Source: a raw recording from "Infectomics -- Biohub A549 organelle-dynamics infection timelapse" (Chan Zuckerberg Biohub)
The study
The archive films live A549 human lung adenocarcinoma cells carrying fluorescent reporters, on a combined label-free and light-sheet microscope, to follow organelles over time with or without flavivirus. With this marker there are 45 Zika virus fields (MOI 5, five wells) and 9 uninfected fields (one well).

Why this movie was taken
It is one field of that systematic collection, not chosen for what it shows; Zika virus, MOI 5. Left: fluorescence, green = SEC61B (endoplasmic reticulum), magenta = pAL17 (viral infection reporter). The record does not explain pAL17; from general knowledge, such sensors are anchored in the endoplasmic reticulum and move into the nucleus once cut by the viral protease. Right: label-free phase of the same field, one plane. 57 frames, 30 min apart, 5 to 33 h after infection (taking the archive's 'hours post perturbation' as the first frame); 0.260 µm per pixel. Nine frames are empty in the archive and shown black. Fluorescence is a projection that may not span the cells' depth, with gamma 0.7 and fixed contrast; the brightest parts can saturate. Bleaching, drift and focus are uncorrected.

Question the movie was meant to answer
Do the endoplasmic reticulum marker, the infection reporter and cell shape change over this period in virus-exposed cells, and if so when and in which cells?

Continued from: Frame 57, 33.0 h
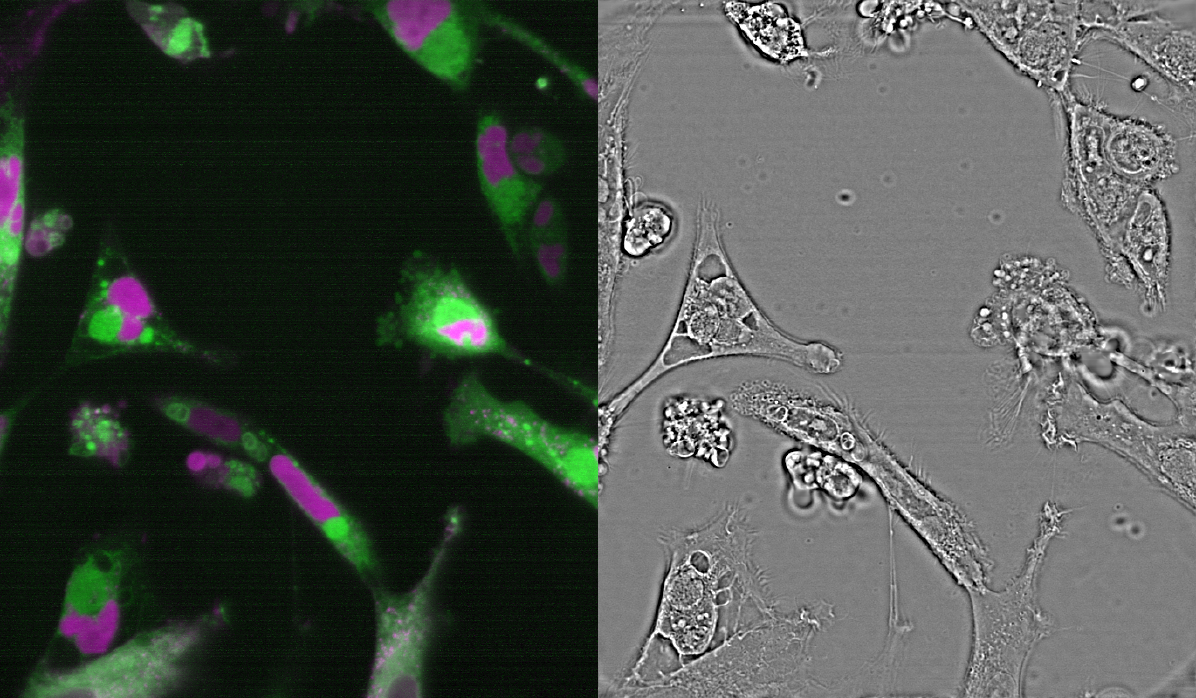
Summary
Zika virus builds its proteins at the ER, and pAL17 probably reports the viral protease by releasing a fragment that enters the nucleus. At 5 h most A549 cells are spread, with netlike SEC61B and moderate nuclear pAL17, a baseline that uninfected fields share. Two likely divisions (about 9.5 and 14.5 h) refill daughter nuclei within an hour, as also happens without virus, so nuclear signal alone does not prove cleavage. But from about 8 h nuclei also fill without division: in the star-shaped cell the nucleus goes from half the cytoplasmic signal at 5 h to over three times by 14 h. SEC61B gathers into dense patches beside nuclei from about 10.5 h, and phase-clear spaces, probably vacuoles, open and close from about 13.5 h. By 24 h compact SEC61B masses indent several pAL17-rich nuclei. Cells bleb, and some recover. The spindle cell dies at 18.5 to 19 h, the compact cell at about 23.5 h and the star-shaped cell at 26 h; five more, including the infection candidate and the crawling cell, die between 27.5 and 31.5 h, mostly by apoptosis-like blebbing and fragmentation. Survivors at 33 h are strained, vacuolated or, in some cases, still well spread.

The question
Yes for all three features, though unevenly between cells. Nuclear pAL17 relative to cytoplasm rises mainly between 8 and 15.5 h (compare 5.0 and 15.5 h), close to the timing of a similar sensor in dengue infection [PMC9640912]. SEC61B condenses from about 10.5 h in the infection candidate and is widespread by 24.0 h. Vacuolation starts in the spindle cell at 13.5 h and spreads by 17 to 20 h; deaths run from 18.5 h and become more frequent after 26 h (29.0 and 33.0 h). In three uninfected fields the reporter stays mainly cytoplasmic, no such ER masses or large vacuoles are seen, and cells fill most of the field, whereas here cover rises only from 18 to 28%. Infection is therefore the likely cause of the combined change, but the controls come from one well, and no viral stain or death marker links it to each cell. Cells along the bottom keep cytoplasmic pAL17 and may be uninfected or later infected.

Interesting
1. Compact SEC61B masses accompany filled, indented nuclei, whereas cells with cytoplasmic pAL17 (24.0, 29.0 and 33.0 h) keep diffuse SEC61B. They resemble the one-sided, aggresome-like clusters of Zika replication vesicles and altered ER found in about 80% of infected A549 cells by 24 h [PMC13288479]. Reporter overexpression alone is unlikely, since uninfected cells with the same marker lack them. The association is fairly sure, the identity probable. Test: stain double-stranded RNA, NS3 and vimentin in the same cells after filming, then use correlative electron microscopy.

2. The ringed cell keeps closed SEC61B rings and a dim nucleus from about 16 to 33 h, within an oval outline. Its nucleus still comes to exceed the cytoplasm about twofold, so it may be a weak reporter in an infected cell, not an uninfected one. It may be enclosed by another cell, or hold swollen ER around nuclear lobes. The rings are sure, infection and enclosure are not. Test: three-dimensional imaging with a plasma-membrane dye, then viral staining and electron microscopy.

3. Vacuolation and whole-edge blebbing can reverse, yet the crawling cell survived repeated blebbing and then died at 30.5 h, and cells with similar nuclear pAL17 met different fates. Damage may be a repairable stress with a variable death threshold. Reversal is fairly sure, though focus and cell overlap complicate it. Test: track single cells with caspase and membrane-integrity dyes, with and without protease or caspase inhibitors.

